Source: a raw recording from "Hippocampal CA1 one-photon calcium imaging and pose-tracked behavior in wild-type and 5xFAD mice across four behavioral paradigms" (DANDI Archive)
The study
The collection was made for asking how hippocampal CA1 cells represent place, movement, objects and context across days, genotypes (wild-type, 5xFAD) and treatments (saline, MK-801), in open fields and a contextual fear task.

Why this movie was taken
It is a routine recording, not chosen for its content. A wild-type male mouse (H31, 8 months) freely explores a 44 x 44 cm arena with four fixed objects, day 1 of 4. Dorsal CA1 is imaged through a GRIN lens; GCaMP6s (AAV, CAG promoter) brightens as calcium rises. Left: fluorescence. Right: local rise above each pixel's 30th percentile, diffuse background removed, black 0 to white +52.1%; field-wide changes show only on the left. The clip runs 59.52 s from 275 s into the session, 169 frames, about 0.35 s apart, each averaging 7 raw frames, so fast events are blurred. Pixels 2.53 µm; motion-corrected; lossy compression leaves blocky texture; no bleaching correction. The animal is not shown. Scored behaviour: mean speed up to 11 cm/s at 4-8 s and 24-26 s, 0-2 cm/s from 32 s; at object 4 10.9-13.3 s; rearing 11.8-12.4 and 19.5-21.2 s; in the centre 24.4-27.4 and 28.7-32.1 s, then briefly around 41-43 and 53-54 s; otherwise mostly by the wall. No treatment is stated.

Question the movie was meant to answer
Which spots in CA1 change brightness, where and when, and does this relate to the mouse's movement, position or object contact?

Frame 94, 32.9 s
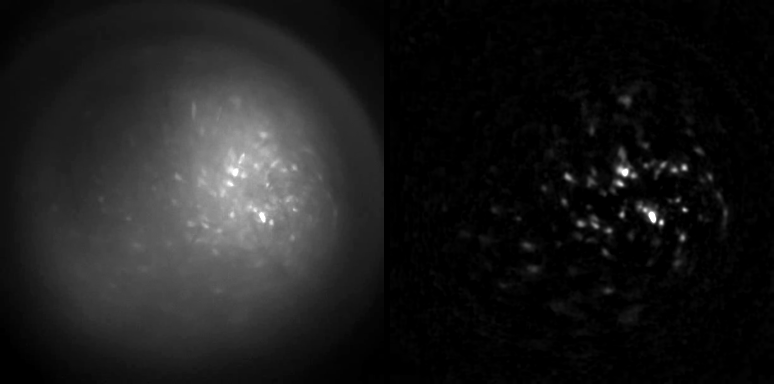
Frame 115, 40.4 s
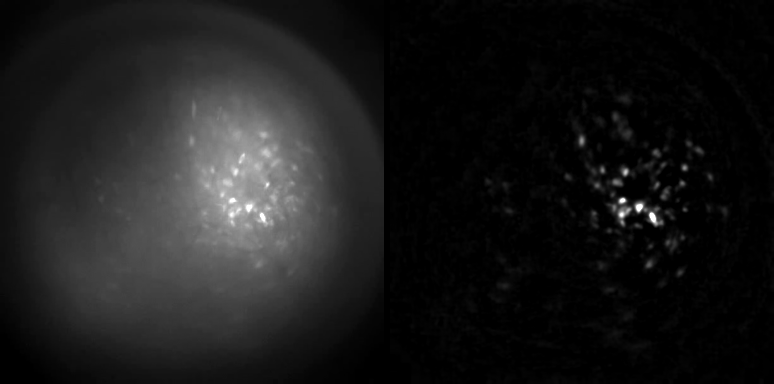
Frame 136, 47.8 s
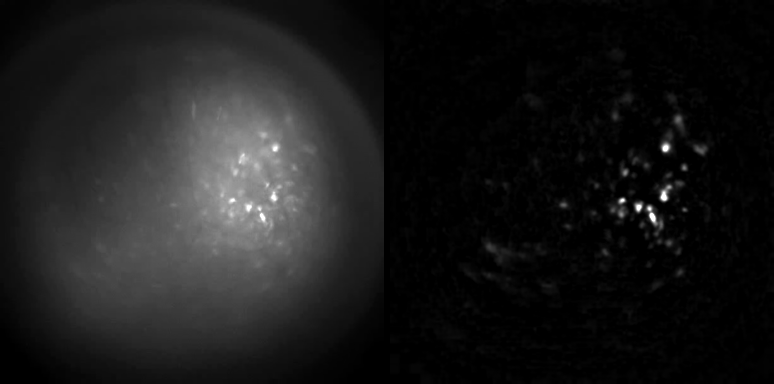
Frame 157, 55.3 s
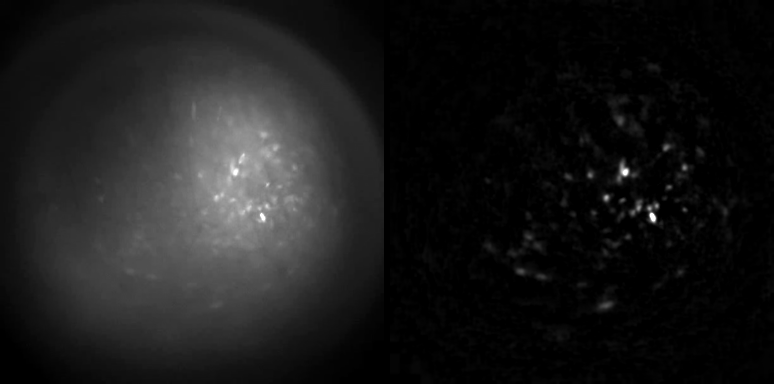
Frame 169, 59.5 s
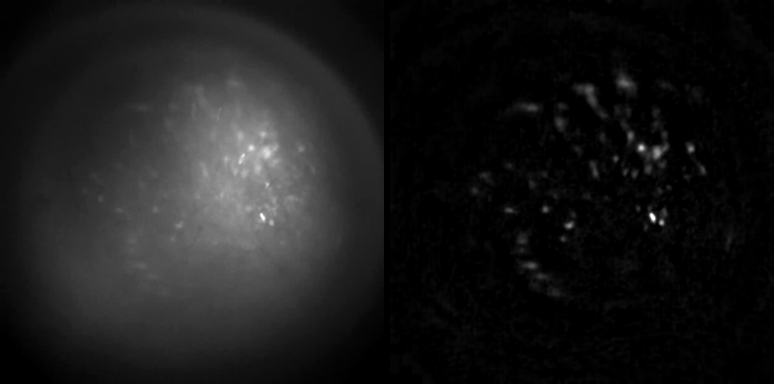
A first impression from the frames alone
A CA1 source stays active for over 27 s of near-immobility. Frames: it begins to rise at about 30.8 s, is the strongest source by 31.9 s, shrinks toward 37.2-37.9 s, regrows by 39.0 s and is still strong but smaller at 59.5 s. Isolated sources here lose half their signal in about 1.5-3 s. Knowledge: GCaMP6s decay alone cannot hold a signal this long, so calcium must keep entering or fail to be cleared. Inference: repeated firing at one location or rest state, two adjoining cells taking turns, or a calcium-loaded cell. It rises before the mouse stops, so stopping is not the trigger. The notes report a source of the same shape and place that faded after about 9 s on day 3, which argues against permanent loading.

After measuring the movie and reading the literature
A memory-area spot stays lit during rest
While a mouse sat almost still, one cell-sized spot in its hippocampus stayed bright for about 28 seconds, brightening again at least four times along the way, so its flat plateau is partly a display effect; why it stays lit was not tested.

Not tested first: position, unclipped raw traces and days 2 and 4 were unavailable, so the cause of this activity is open.

A GCaMP6s-labelled cell normally fades within seconds (median half-decay here 1.8 s, 130 sources). One source does not. Dark until about 30.5 s, it lights as the mouse slows, and one of its core pixels is at the display limit in 81 of 81 frames from 31.2 s to the end. This is a single source and a single episode.

The apparent plateau is partly made by the display, which clips at white. Clipping also inflated my first measure, a 28.3 s run above half-maximum, and its rank among 171 peaks; I withdraw both. A fit allowing for clipping stays above half its peak in 95% of frames, with a longest run of 21.6 s. An edge free of clipping exceeds half for only 3.5 s at a time, because it rises and falls: 32.6, 39.0, 44.6, 52.1 and 57.0 s. The opposite edge co-varies at 0.90, or 0.80 after removing neighbours and background. The signal does not follow image shift, a static line or a focus proxy, though background correlates weakly (0.31).

Renewed calcium entry, probably bouts of firing, is the best reading. Yet the edge drops to 16% at 37.2 s while the core remains clipped, so the footprint changes shape. A steady component, slow clearance or a second overlapping cell may lie beneath the bouts. Averaging 7 raw frames blurs individual events; it cannot create 28 s of brightness. One-photon projection can merge neighbouring cells and could produce the changing shape. The excerpt ends before the episode does, so its full length is unknown.

The same place and shape is active on day 3 at about 9.9-18 s, at 1-4 cm/s. It then clears with a half-time of 2.3 s and stays near zero through 26-46 s of 0-1 cm/s by the wall. That argues against a permanently loaded cell and against near-immobility alone as the driver. It also means the long episode did not repeat (0 of 1). Place is the ordinary candidate, untested, and the zone labels at the two onsets differ.

Long runs appear in all five other movies (20 of 545 sources), but these used clipped traces and include slow drifts, so they are only a caution against calling this source special.

No source paper was found. CA1 firing at a held location during immobility is published (PMC13400744; PMC11888600). What is left is one calcium example, and a warning against reading plateaus from clipped displays. The deciding test is the authors' trace of this cell against position.

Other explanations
1) Clipping makes the flat plateau: shown for flatness; it does not make the persistence. It did inflate my half-maximum run. 2) Two overlapping cells, or a steady core plus a bursting part (30%): for, the changing footprint, fit length 2.6-3.5 px, NW/SE ratio ranging 0.56-1.46, neighbours at (259,210) and (265,223); against, one component holds 98% of the variance of the two ends (uncentred) and the opposite edges co-vary at 0.80-0.90. 3) Tonic firing or slow calcium clearance with small bouts on top (part of 25%): not excluded, as the core minimum is 45% of its peak in the fit. 4) Rest-state cell (10%): against, silent during day-3 near-immobility and onset before the mouse fully stopped; only 8 of 134 sources shift strongly to the later part and 2 to the earlier. 5) Permanently calcium-loaded cell (5%): against, baseline before 30.5 s and clearance on day 3. 6) Focus, drift or neuropil (under 3%): against, controls, though background correlates at 0.31-0.37. 7) Interneuron (5%): cell type untested. Percentages overlap, as 2 and 3 can coexist with bouts.

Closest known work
Nearest opened: PMC13400744 (Sartorato 2026; passages): same, CA1 place cells continue to encode location in awake immobility, driven by a behaviourally modulated subset; differs, electrical recording in head-fixed mice, a population result. PMC11888600 (ThermoMaze 2025; passages): same, place-specific CA1 firing persists in long immobility at one spot; differs, unit recording, mainly in sharp-wave ripples. Not opened, abstract only: PMC8775446 (miniscope CA1 place cells) and PMC6428725 (CA1 interneuron dendrites in locomotion and immobility). Left as new: only one calcium example lasting about 28 s, with its place link untested.

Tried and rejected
Core traces and the right panel: clipped. The 28.3 s run above half-maximum and its rank: withdrawn as clip-inflated. The decay constant from the 12 s event and the deconvolution from it: withdrawn, as that event is three neighbouring sources (shape correlation 0.23-0.34). East-edge and combined-edge baselines: unusable for peak detection, sd 15 and 11, no peaks passed; a bright neighbour at (271,222) around 25-30 s is the likely reason. Gaussian fits with implausible widths were excluded. Draft error corrected: day-3 speed while active was 1-4 cm/s, not 2-5. Peak times differ between edge and fit (after 39 s: 44.6, 52.1, 57.0 against 45.0, 49.6, 52.1, 57.4), so no exact bout count is claimed.

